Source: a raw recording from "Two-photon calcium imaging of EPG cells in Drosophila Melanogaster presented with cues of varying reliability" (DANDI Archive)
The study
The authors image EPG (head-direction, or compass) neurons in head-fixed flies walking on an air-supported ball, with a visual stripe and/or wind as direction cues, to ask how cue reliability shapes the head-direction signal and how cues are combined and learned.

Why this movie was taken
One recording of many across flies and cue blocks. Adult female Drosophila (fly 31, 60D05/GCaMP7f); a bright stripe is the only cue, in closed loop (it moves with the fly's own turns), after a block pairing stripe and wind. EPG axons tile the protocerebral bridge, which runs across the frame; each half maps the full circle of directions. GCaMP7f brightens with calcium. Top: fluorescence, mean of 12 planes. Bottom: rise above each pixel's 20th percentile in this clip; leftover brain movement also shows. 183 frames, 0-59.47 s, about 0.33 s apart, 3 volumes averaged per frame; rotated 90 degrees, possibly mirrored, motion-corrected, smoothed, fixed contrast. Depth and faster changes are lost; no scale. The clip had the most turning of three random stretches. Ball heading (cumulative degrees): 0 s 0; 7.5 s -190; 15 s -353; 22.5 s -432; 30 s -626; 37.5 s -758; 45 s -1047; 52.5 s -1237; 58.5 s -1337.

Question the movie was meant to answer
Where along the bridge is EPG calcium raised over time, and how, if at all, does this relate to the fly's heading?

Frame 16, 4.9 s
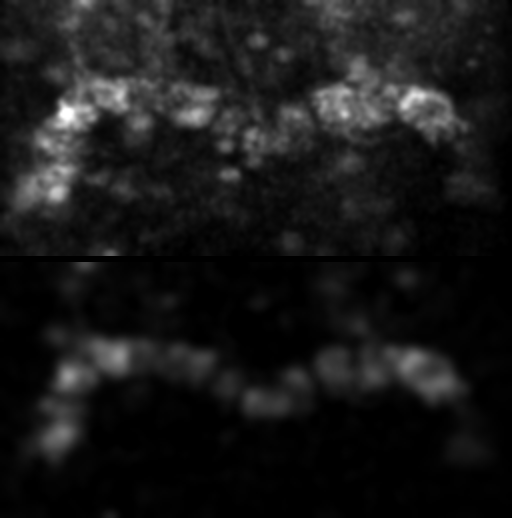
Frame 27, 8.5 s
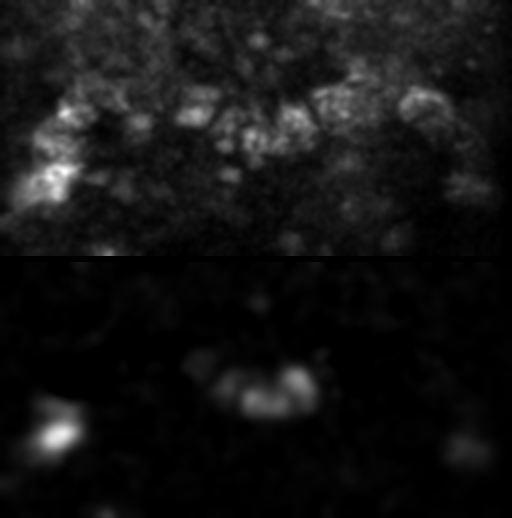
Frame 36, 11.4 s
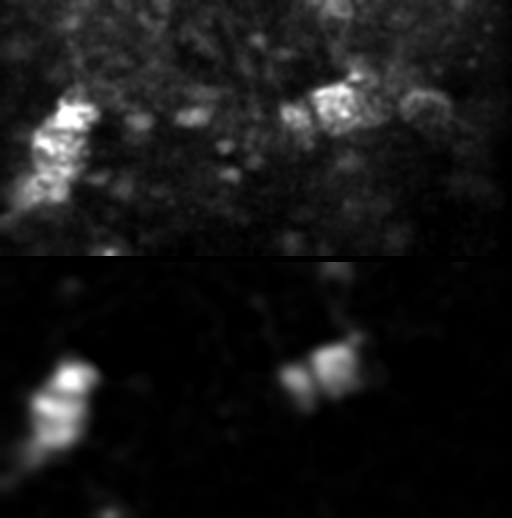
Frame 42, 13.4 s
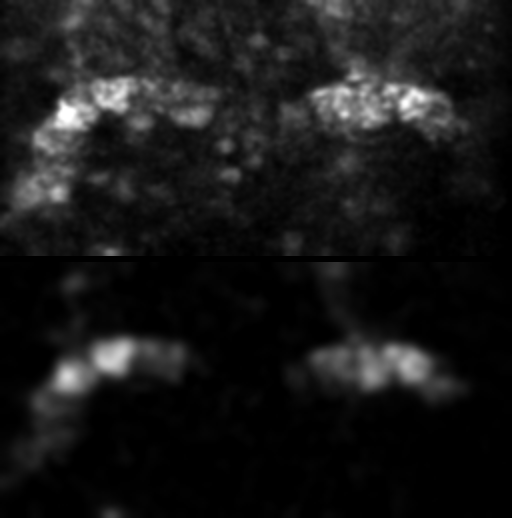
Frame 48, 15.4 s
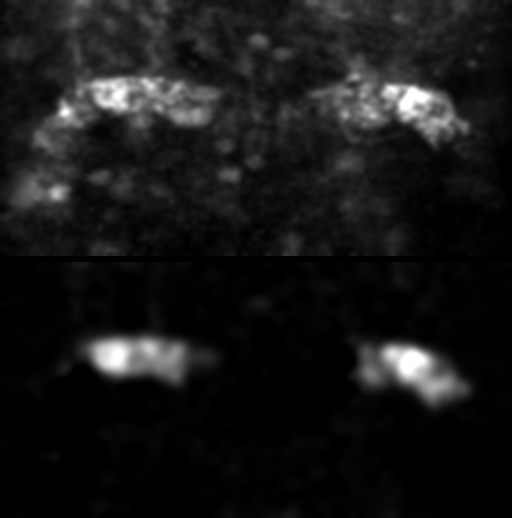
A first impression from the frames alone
The bump dims and spreads in the same heading sector on all four passes. The frames show dim activity along much of the bridge at 4.2-5.6 s, 21.6-24 s, 38.6-39.5 s and 50-53 s. The supplied headings, interpolated between samples, put all four in one sector: -114 at 4.5 s and -177 at 6 s; -432 (=-72) at 22.5 s and -519 (=-159) at 24 s; -838 (=-118) at 39 s; -1200 (=-120) at 51 s and -1237 (=-157) at 52.5 s. The states at 4.9 and 52.6 s look alike across the bridge although they are 48 s apart. Compact bumps hold near headings of about 0, 170 and +80 to +115, but I see none held in this sector. The earlier notes treated these as separate failures caused by a mismatch or a fast turn. A shared sector suggests instead that the stripe drives or anchors the compass poorly there, for example if it is behind the fly, in a display gap, or weakly learned. Turning speed alone is a weak explanation, because the dim state persisted at 21-22.5 s while the ball turned only 29 degrees. Caveats: four passes from one fly, the sector was noticed afterwards, heading is sampled coarsely, and midline and second-tip glomeruli have low resting fluorescence.

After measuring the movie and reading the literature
Fly compass signal spreads during turns through one sector
In one fly following a bright stripe, the activity marking its heading was broader than usual on all four swings through one quarter of the circle, but most deep losses of focus came at other headings and a special role for that quarter is not established once turning speed is allowed for.

EPG compass cells normally hold one patch of raised calcium in each half of the bridge, and its position follows heading. The first reader saw it dim and spread in one heading sector on four passes. I measured activity in 48 regions along the bridge and how concentrated it was (PV length).

What speaks against a special sector comes first. Only 3 of 9 deep dips lie in the trough, which holds the cycle's lowest frame in 1 of 4 cycles. After speed control and correction for choosing the sector afterwards, p is 0.065 or 0.09, and dropping one cycle at a time gives 0.02 to 0.52. The tests that would decide it, absolute stripe position and this fly's other trials, cannot be run here.

What is seen: on 4 of 4 passes in one fly, average compactness is lower there than in the rest of the cycle, 0.37 against 0.58 overall. The trough is later than claimed, -90 to -180, and the bump is often compact between -45 and -90. The paper's fit criterion fails in about 40% of trough frames. Dimming is clear on 1 of 4 passes; on the others total dF/F is not reduced, and a tip with low resting fluorescence exaggerates it.

Cause is untested. The fly swept the sector fast, 25 of 34 frames above 30 deg/s. Dips accompany large relocations, median 118 degrees of bump displacement against 55 in compact frames, though two dips show none. Speed does not explain everything: an adjusted effect of about -0.15 remains, a calcium-lag model predicts no drop, published E-PG width is flat with turn velocity, and the same fly's earlier clip stays compact in 21 fast frames. I favour broadening during fast relocation at about 45%, and weak stripe anchoring at 15%. My earlier idea of preferred bump positions is withdrawn: clustering matches heading occupancy.

Could processing produce it? Coarser time averaging changes the gap little (0.30 vs 0.58 becomes 0.27 vs 0.55 over five frames), but finer times are lost, so brief saccades could hide. The 12-plane mean could weaken the deep or faint tip, yet the same sites hold a compact bump in the fly's other clip. Choosing the clip with most turning enriches fast sweeps and limits the sample to four passes. Motion and bleaching are excluded, and a display gap nearly so.

The nearest paper opened is the source, PMC12321575, where more informative cues narrow the bump; the passages read do not analyse heading sector. What is left as new is one suggestive association in one fly.

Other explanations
1) The stripe anchors the compass weakly in that sector, about 15%. For: 4 of 4 passes; speed-adjusted trough effect -0.22. Against: the search-corrected p after speed control is 0.065 or 0.09 (linear map), and 0.52, 0.25, 0.34, 0.02 when cycles 1-4 are dropped in turn; 6 of 9 dips lie elsewhere; stripe azimuth unknown.
2) Unstable bump late in the clip, mixed with chance overlap of four passes, about 20%. For: 10 of 18 very diffuse frames are in cycle 4. Against: dropping cycle 4 strengthens the sector effect (p 0.02).
3) Calcium smear of sub-sample saccades, about 12%. Heading every 1.5 s cannot exclude it; the forward model cannot see it.
4) Display gap, under 3%: the panorama covers 360 degrees, with one of 12 upper-row panels missing on the right.
5) Depth or resting brightness, about 5% for the spread, though it explains part of the apparent dimness.
6) Motion or bleaching, under 2%.

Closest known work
Nearest: PMC12321575 (opened, passages): same data; more informative cues give a narrower, higher bump. Left as new: only the within-trial association with heading, in one fly. PMC5440168 (opened, passages): E-PG bump width flat across turn velocity; argues against turning alone, no sector effect seen. PMC9729112 (opened, passages): tests bump amplitude against rotational speed, schematic showing higher amplitude at higher speed; dopamine strengthens cue influence; no sector effect seen. PMC12724720 (opened, passages): bump magnitude rises with turning speed; no sector effect seen. PMC9584540 (opened, passages): theory of several bumps in attractors. Kim 2017 and Seelig & Jayaraman 2015 on bump jumps are recalled, not opened: a lead only.

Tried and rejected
Display gap; motion, background, bleaching; inability of those glomeruli to hold a bump. Preferred bump positions: my earlier idea, not supported beyond heading occupancy. Cross-fade between two compact bumps: approximates much of passes 1-3, fails pass 4, and one broad bump does as well on pass 2. Second harmonic: no extra two-bump component (0.42 in, 0.57 out). The data-driven phase map compressed eight bins to nearly one phase, so the key tests were repeated on a linear map. Uncorrected circular-shift tests gave p near 0 and are not relied on: four passes, speed tied to heading. 15982001 not opened: almost no turning.

